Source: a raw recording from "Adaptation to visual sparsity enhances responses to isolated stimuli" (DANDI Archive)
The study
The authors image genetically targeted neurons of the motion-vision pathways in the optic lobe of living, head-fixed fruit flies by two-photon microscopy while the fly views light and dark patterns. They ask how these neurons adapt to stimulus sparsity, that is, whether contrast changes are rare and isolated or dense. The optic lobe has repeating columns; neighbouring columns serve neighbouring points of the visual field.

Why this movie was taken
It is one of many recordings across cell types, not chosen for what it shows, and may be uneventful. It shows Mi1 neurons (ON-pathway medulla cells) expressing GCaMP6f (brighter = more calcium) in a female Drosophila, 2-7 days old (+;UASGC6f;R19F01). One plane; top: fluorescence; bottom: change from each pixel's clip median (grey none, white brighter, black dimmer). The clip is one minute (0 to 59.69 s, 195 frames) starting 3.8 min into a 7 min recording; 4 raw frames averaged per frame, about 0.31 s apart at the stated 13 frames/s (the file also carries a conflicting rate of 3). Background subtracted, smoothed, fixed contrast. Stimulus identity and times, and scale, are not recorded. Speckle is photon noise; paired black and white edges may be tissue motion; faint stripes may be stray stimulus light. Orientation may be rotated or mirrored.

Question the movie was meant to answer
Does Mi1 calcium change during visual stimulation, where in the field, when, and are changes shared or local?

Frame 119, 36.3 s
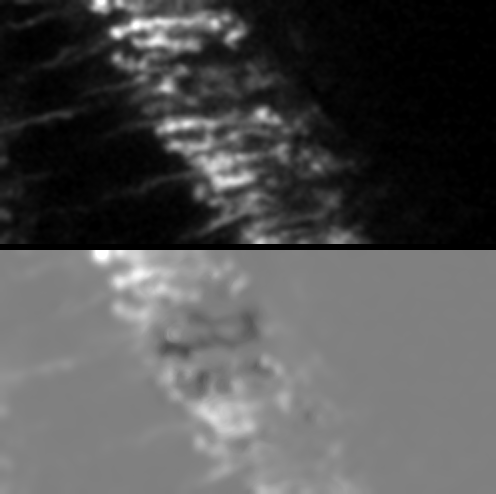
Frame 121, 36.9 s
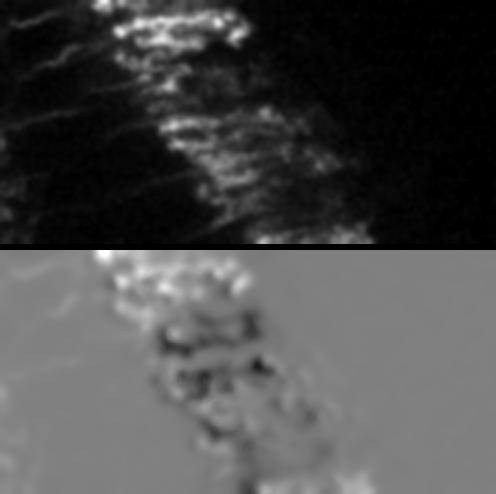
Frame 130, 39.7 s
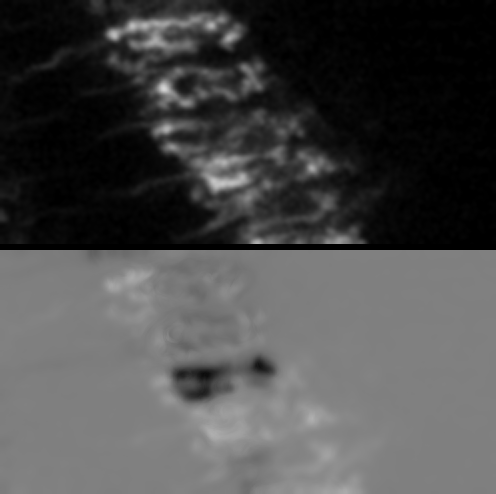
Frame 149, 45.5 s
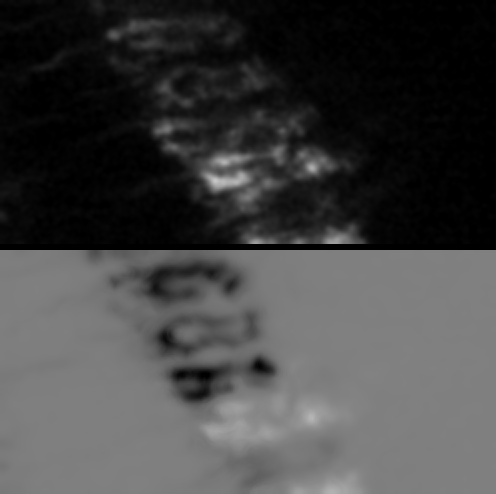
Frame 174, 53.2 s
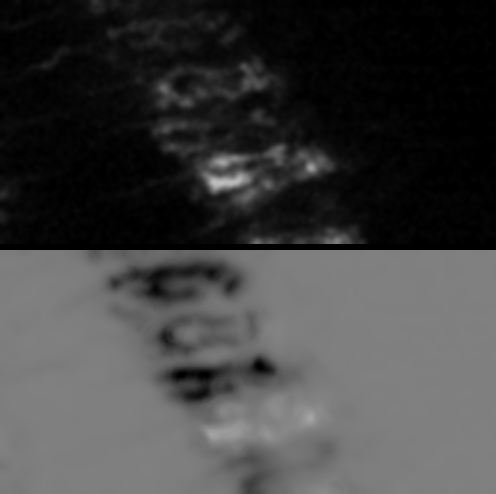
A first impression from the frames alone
Mi1 calcium switches from fast column-by-column fluctuation to a slow, almost static state, without a drop in mean in the fourth arbor. Seen: from about 8 to 36 s the columns brighten and dim within a second. After about 40 s they change only over seconds, and the same pattern persists from 45.5 to 56 s. Per my notes, the fourth arbor's frame-to-frame fluctuation falls from roughly 15-20% to about 6% while it stays bright, so the quieting is not just low signal. The first 3.7 s was also nearly static. Inference: the clip may hold a quiet epoch, a dynamic epoch of roughly 30 s and a second quiet epoch, as if a changing pattern ended or froze. Alternatively, the circuit or the fly changed state. This would be an internal marker of stimulus epochs in a file without stimulus times.

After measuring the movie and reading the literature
Fly visual neurons calm when the screen changes
After about 36 seconds the fast flicker of calcium in these fly visual neurons shrinks, at the same moment that a faint stripe, probably stray screen light, appears in the dark background, so the switch most likely marks a change in what the fly was shown.

Mi1 neurons relay brightening in each column of the fly's visual map. The first reader saw their calcium pass from rapid flicker to a slow, nearly fixed pattern after about 36 s, in all columns.

The general form of that claim fails. Relative to brightness, fluctuation falls clearly in two of five arbors, and only the fourth also stays bright. Arbors 1-3 mostly dim. What falls in all five, and in 99% of small blocks, is absolute fluctuation. The fourth arbor is the firm case: 9.3% becomes 3.5-4.0% at similar brightness, surviving split-half, brightness-matching and motion checks. It first dips by half for about three seconds.

Two causes were offered: a stimulus epoch ending, or a change inside the fly. The log and the rest of the recording are missing, and one minute contains one main switch, so a correlation test has little power: shift tests against absolute fluctuation give p 0.03-0.15, and against relative fluctuation nothing. The stronger evidence is where and when a second signal changes. A faint stripe in tissue-free background is absent from 6.2 to 36.3 s and returns at 36.3 s; the arbors' absolute change points are 36.3-37.5 s. The stripe rises in four of five regions tested, while top-right background level, clipping and control frequencies stay almost unchanged. Brain activity should not make it. I read it as stray screen light. Its link to a 180 Hz projector rests on an assumed line count and on another laboratory's equipment.

One of two other Mi1 flies shows a similar stripe-poor interval of about 29 s with higher calcium and absolute fluctuation, but lower relative fluctuation. The other Mi1 fly has stripes with sharp events about every six seconds, so the striped state is not always quiet. The calm first 3.7 s here lacks the stripe and is therefore not the same state as the end. The reader's quiet-active-quiet scheme is thus only partly supported.

Averaging and excerpting matter. Four raw frames were averaged, so flicker faster than about 1.6 Hz is attenuated or aliased and 'static' means only slow at this rate; averaging was constant throughout and cannot create a switch. The median-subtracted panel exaggerates lasting patterns, and I measured the top panel.

The record says dense and sparse stimuli were compared, so such switches are expected; the paper was not found. The nearest opened paper shows sustained Mi1 plateaus to flashes. What remains is modest: arbors relax at different rates in one switch of one fly, cause untested, and a background stripe may help locate screen changes in files without stimulus times.

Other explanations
1. Spontaneous circuit or fly-state change on an unchanged screen. For: slow relaxation in several arbors; shift tests mostly not significant. Against: stripe switches in tissue-free background at the same time. About 6%.
2. Tissue motion or focus change. For: sideways shift changes near 38 s; arbor 3 pattern changes. Against: shift explains 8-13% of fast variance before and 1-25% after; arbor 4 keeps pattern and brightness. About 3% for the whole switch; may contribute to arbor 3.
3. Photon noise or dimness. Rejected for arbor 4. In arbors 1-3 the visible quieting is mostly loss of brightness.
4. Stripe unmasked by a dimmer background or clipping. Tested: equal background and zero fraction top right, control frequencies unchanged, offsets of -10 to +10 change amplitude only from 6.0 to 8.0. Not supported in this movie; less certain in Mi1 828.
5. Stripe is electrical interference unrelated to the screen. Not testable here; it would have to switch with the neurons by chance. About 3%.
6. Bleaching. Against: abrupt change and recovery of arbor 4.

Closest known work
Nearest opened: PMC13211874 (matched passages). Mi1 GCaMP6f responds to light onset with a transient that decreases to a sustained plateau. Same: cell type, indicator, sustained stimulus-driven calcium. Different: short full-field flashes, no epoch switch.
PMC10256145 (passages): a dynamic surround reduces and reshapes medulla-neuron responses; Mi1 contrast normalisation plotted from earlier work; 180 Hz projector refresh at 8-bit depth. Different: 1 s steps, no slow relaxation.
PMC11450186 (passages): 4 s grey before 20 Hz noise. Same: grey-to-noise design. Different: returned passages concern other cells.
PMC8371135 (passages): ternary noise and grey baselines in Tm9, Tm4, T5.
Left as new: only this example, and the use of the background stripe as an epoch marker, which none of the passages read mentions; I did not search for stripe artefacts specifically.

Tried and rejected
Fractional fluctuation as an epoch marker: fails in 3 of 5 arbors and in Mi1 828; change points on it scatter for c1-c3. Motion and photon noise as causes in arbor 4. Clipping or background level as cause of the stripe. Calm start equal to calm end: rejected, stripe absent at the start. Left-low region for the stripe: dominated by axon and tissue light, not usable. L5 and Tm2 backgrounds: other frequencies, uninformative. Exact refresh rate from phase advance: aliased by 4-frame averaging and uncertain frame rate.

